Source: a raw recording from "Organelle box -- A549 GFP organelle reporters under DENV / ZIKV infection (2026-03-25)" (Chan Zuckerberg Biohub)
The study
Live A549 human lung adenocarcinoma cells, each well carrying one GFP-tagged organelle marker (NPM1, H2BC21, ACTB, SLC3A2 or G3BP1), were imaged in 3D every 6 hours on a spinning-disk confocal in two uninfected control wells, a Dengue-virus well and a Zika-virus well.

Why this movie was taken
It is one field of the Zika-virus well D5 (9 fields with this marker), part of a systematic collection and not chosen for what it shows. Left panel: GFP-tagged G3BP1, a marker for stress granules, as the archive's maximum projection, which may not span the cells' whole depth; gamma 0.7, fixed contrast, brightest parts can saturate. Right panel: label-free phase of the same field, one plane, reconstructed from brightfield. 0.353 µm per pixel. Only 4 frames, at 0, 6, 12 and 18 h after the first; filming began a few hours after virus was added, exact delay and dose not given. No channel reports which cells are infected. Cells can move, divide or detach unseen between frames. No correction for bleaching, drift or focus. Fields of one well may overlap and are not independent replicates.

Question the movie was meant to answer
In a well given Zika virus, do the distribution and brightness of G3BP1 and the shape and number of the cells change or stay the same over 18 h?

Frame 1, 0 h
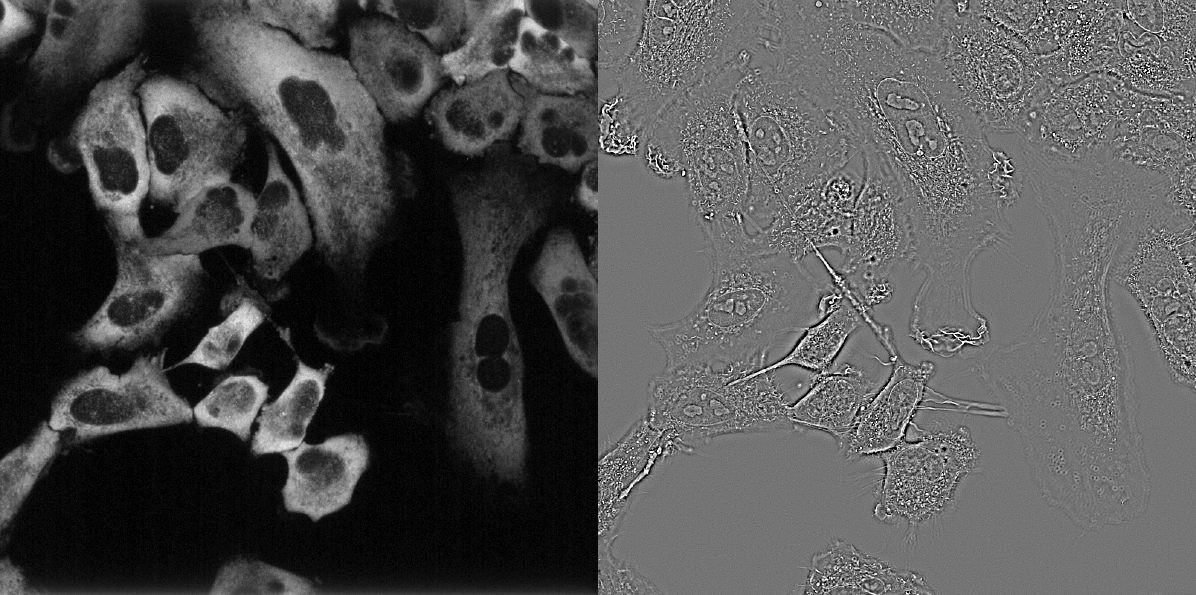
These A549 lung carcinoma cells carry GFP-tagged G3BP1, an RNA-binding protein of the cytosol. From other work, G3BP1 stays dispersed while ribosomes are busy translating. When stress stalls initiation, for example when PKR senses viral double-stranded RNA and phosphorylates eIF2α, mRNAs released from polysomes bind G3BP1 and condense with it into stress granules. Zika virus replicates on ER membranes and, in other studies, often suppresses granule assembly and recruits G3BP1 to help its own replication. So a lack of granules would not prove a lack of infection, and no channel here shows which cells are infected.

At this point, a few hours after virus was added, the cells look unstressed by this measure: G3BP1 fills the cytoplasm diffusely, is largely excluded from nuclei, and forms no obvious large, bright granules. Fine specks over some nuclei are probably cytoplasm above or below them in the projection, or noise. Small compact cells appear brighter than broad, flat ones, perhaps because they are thicker, though expression may also differ. Nuclei vary too: some are lobed, and one elongated cell has two abutting nuclear profiles. Phase shows intact nucleoli, ruffled edges and thin processes in a sparse, spread, adherent population with open space to move into.

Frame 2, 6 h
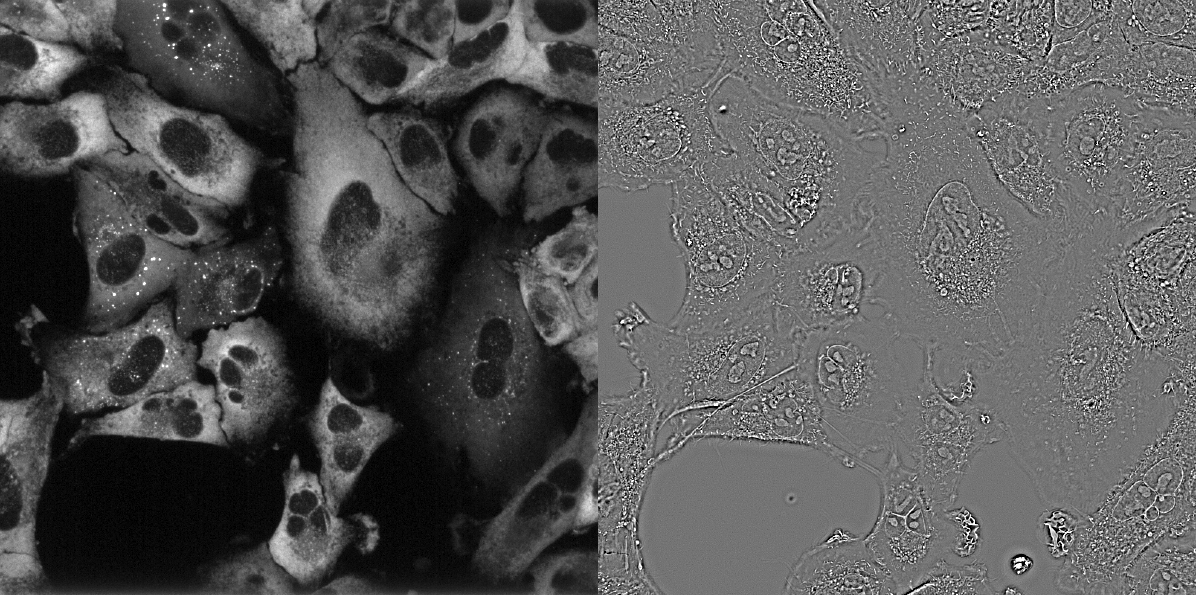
G3BP1 condensates, probably stress granules, have assembled in a subset of cells: about five now carry bright puncta, typically about 1 µm across, where no cell did at 0 h, while most neighbours remain smooth. The elongated cell with two abutting nuclei is recognisable in both frames, so this is a change within that cell; its paired nuclei have persisted for 6 h, suggesting a stable binucleate state. Its cytoplasm has dimmed by roughly half between puncta, and two other granule-bearing cells are also dim, as expected if G3BP1 moves into condensates, though this cell has also spread and thinned.

This cell-by-cell pattern fits translation initiation stalling in individual cells, probably through PKR sensing viral RNA. A second route is possible: in A549 cells given double-stranded RNA, RNase L destroys mRNA and leaves small round G3BP1 bodies that need no PKR (PMC7008361). G3BP1 alone cannot separate the two, infection is unmarked, and another stress could do the same. Smooth cells may be uninfected, at an earlier stage, suppressing granules or between granule episodes. The granule-bearing cells remain attached and spread. The small compact cells have moved or flattened, but six-hour gaps prevent secure tracking.

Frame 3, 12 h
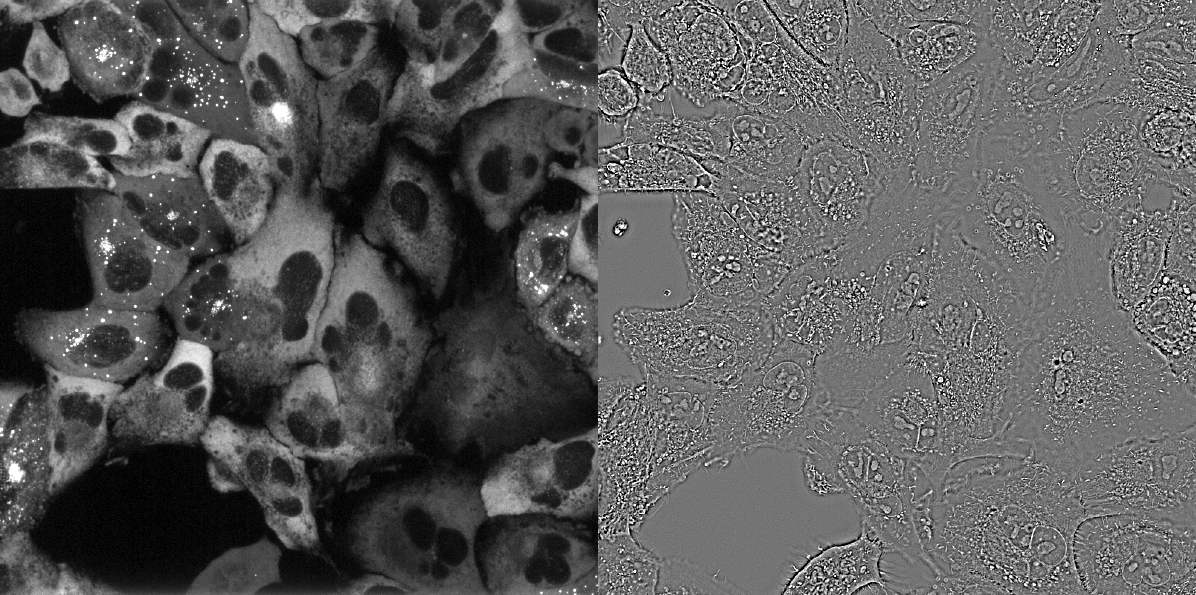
G3BP1 condensation has spread and intensified: about twelve cells now hold condensates, more than twice as many as at 6 h. In several, granules pack into a tight cluster beside the nucleus, with larger, round ones scattered farther out. One cell has a single saturated juxtanuclear mass. The cell at the left-hand gap, probably the granule-bearer seen there at 6 h, has gone from scattered puncta to such a cluster, suggesting coarsening and gathering.

In other systems, microtubules and their motors, including dynein, help granules move and coalesce (PMC3132543). Zika also remodels perinuclear ER, so G3BP1 could instead be gathering near virus: in Huh7 cells it colocalised with Zika envelope protein (PMC6613768), but in A549 cells lacking RNase L it did not concentrate in viral replication organelles (PMC10830107). Without a viral marker these cannot be separated here.

Smooth neighbours persist, fitting asynchronous infection or stress. A dim, smooth cell now lies where the binucleate granule-bearer was; granules may have dissolved, but its paired nuclei cannot be made out, so identity is uncertain. Most granule-bearing cells remain spread. Two compact ones with beaded margins have neighbours' space around them rather than a detached look, and small compact cells stood in the same area at 6 h, so there is no obvious wave of rounding or loss.

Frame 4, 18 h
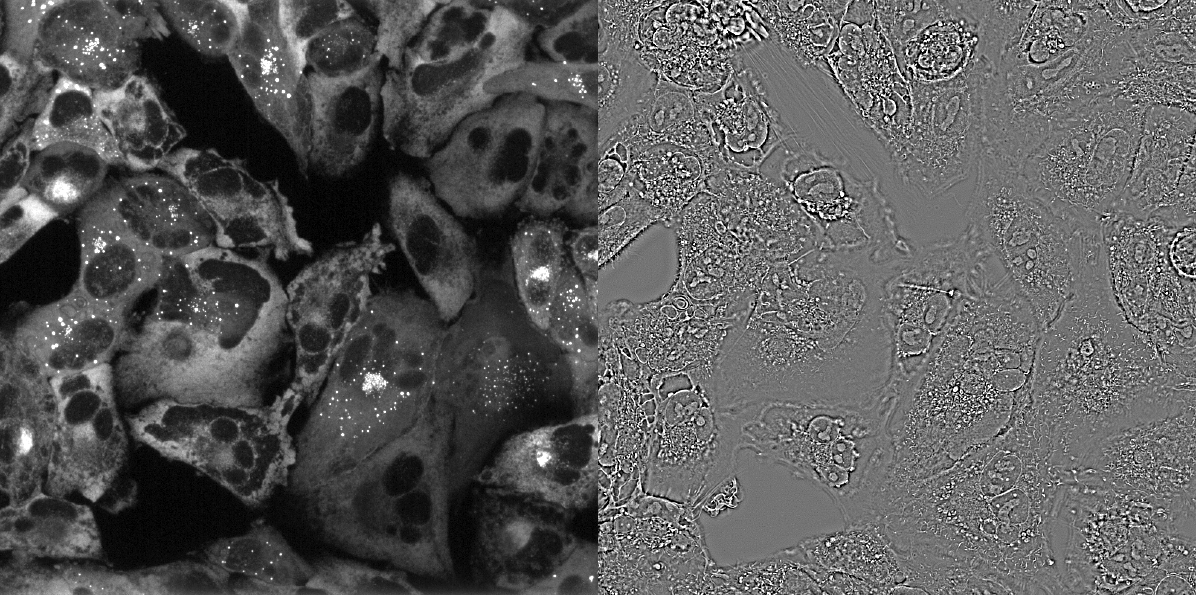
G3BP1 condensation continues to recruit cells: about twenty, roughly half of those in view, now hold condensates, including the broad cell in the lower centre and its dim neighbour. That neighbour lies where a smooth cell lay at 12 h and the binucleate granule-bearer at 6 h; if they are one cell, its granules dissolved and re-formed, but its identity is insecure. Three adjoining cells beside the left-hand gap keep a juxtanuclear cluster plus scattered granules, so their condensates have not merged into one mass. Sustained translational arrest would explain this, but 6 h sampling could miss cycles.

The new feature is damage to cell shape. Four or five cells without large granules now have frayed edges or large, dark, vacuole-like spaces around their nuclei, with organelles drawn into a sharply outlined centre in phase. Zika causes ER-derived vacuolation in other cells (PMC9555206), so this may be cytopathic. A gap has also opened among the upper cells, exactly where a broad granule-bearing cell lay at 12 h. Phase shows parallel streaks resembling retraction fibres leading to a refractile, frayed cell at the gap's end, so that granule-bearer probably pulled back; migration could also do this. Most other granule-bearers stay spread, so granules and damage do not coincide simply.

One smooth cell's nucleus, elongated and only slightly indented beside a granule-bearing neighbour at 12 h, has probably bent into a crescent around that neighbour's contents, suggesting overlap, engulfment or fusion.

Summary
G3BP1 stays dispersed in the cytosol while ribosomes translate. From other work, it condenses with stalled mRNAs into stress granules when initiation fails, for example after PKR senses viral RNA; in A549 cells RNase L can also leave small round G3BP1 bodies (PMC7008361). At 0 h, a few hours after virus was added, G3BP1 was diffuse in the cytoplasm and largely excluded from nuclei, with no obvious large granules. By 6 h about five cells held granules, including an elongated binucleate cell that had been smooth. By 12 h about twelve did, several with a tight juxtanuclear cluster, and by 18 h about twenty.

The cells respond one by one, probably because infection or stress is asynchronous, and many stay smooth. The timing is plausible for PKR: in Zika-infected A549 cells eIF2α phosphorylation rises after 12 h and peaks at 24 h (PMC10653888). Meanwhile, the cells spread into open space, covering about 47% of the field at 0 h and 79% at 18 h, as uninfected cells also do. At 18 h several cells without large granules showed frayed edges or vacuole-like spaces, and a gap had opened where a granule-bearing cell had lain. Most granule-bearers remained spread. Cytopathic effect is possible, but infection was not marked.

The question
G3BP1 distribution clearly changes: diffuse at 0 h, granular in a growing minority at 6 and 12 h, and in roughly half the cells at 18 h. Counted by one strict rule, bright spots rose from 26 to 423. Two other fields of this Zika well did the same (41 to 432 and 21 to 342), while three fields from two uninfected wells stayed low (13 to 28, 28 to 35, 27 to 54), with only isolated specks and one small perinuclear clump. Local brightness rises in the condensates, sometimes to saturation, while cytoplasm between granules often looks dim; total G3BP1 cannot be judged. Cell shape changes too, most notably at 18 h, and no comparable frayed, vacuolated cells were seen in the uninfected fields. Cell number does not visibly collapse and seems higher at 12 and 18 h than at 0 h, but division and migration cannot be separated. The granules therefore go with the Zika well rather than with culture or imaging alone. With one Zika well and no viral marker, the movie cannot show that virus inside each cell caused them, or whether they are stress granules or RNase L bodies.

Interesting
1. Granules and damage mostly separate. The frayed, vacuolated cells at 18 h lack large granules. They might be infected cells in which virus suppresses granules, or cells that had granules between frames. One granule-bearer probably retracted as the upper gap opened, so the separation is not complete. Confidence is low to moderate; image every 10–15 minutes, then stain the same cells for Zika envelope protein and double-stranded RNA.

2. The granules may not all be stress granules. Scattered ones are round and about 1 µm across, as RNase L bodies can be, while the large juxtanuclear clusters look more like canonical stress granules. Confidence is low from shape alone; TIA1, which joins stress granules but not RNase L bodies, and cells lacking PKR or RNase L would tell. By contrast, lobed or multiple nuclear profiles are common in uninfected fields too, so they probably belong to this cell line.

3. At 18 h one nucleus is a crescent around a granule-rich region, while granules stay largely out of the smooth cytoplasm, arguing weakly against fusion. Overlap or engulfment are possible; an uninfected field also shows a nucleus bent against a rounded cell, so virus is not needed. Pressure from a viral replication site is another option, since Zika gathers ER and cytoskeleton beside nuclei in other cells (PMC10766649). The shape is clear, the cause uncertain; membrane dye, 3D stacks and a double-stranded RNA stain would distinguish these.

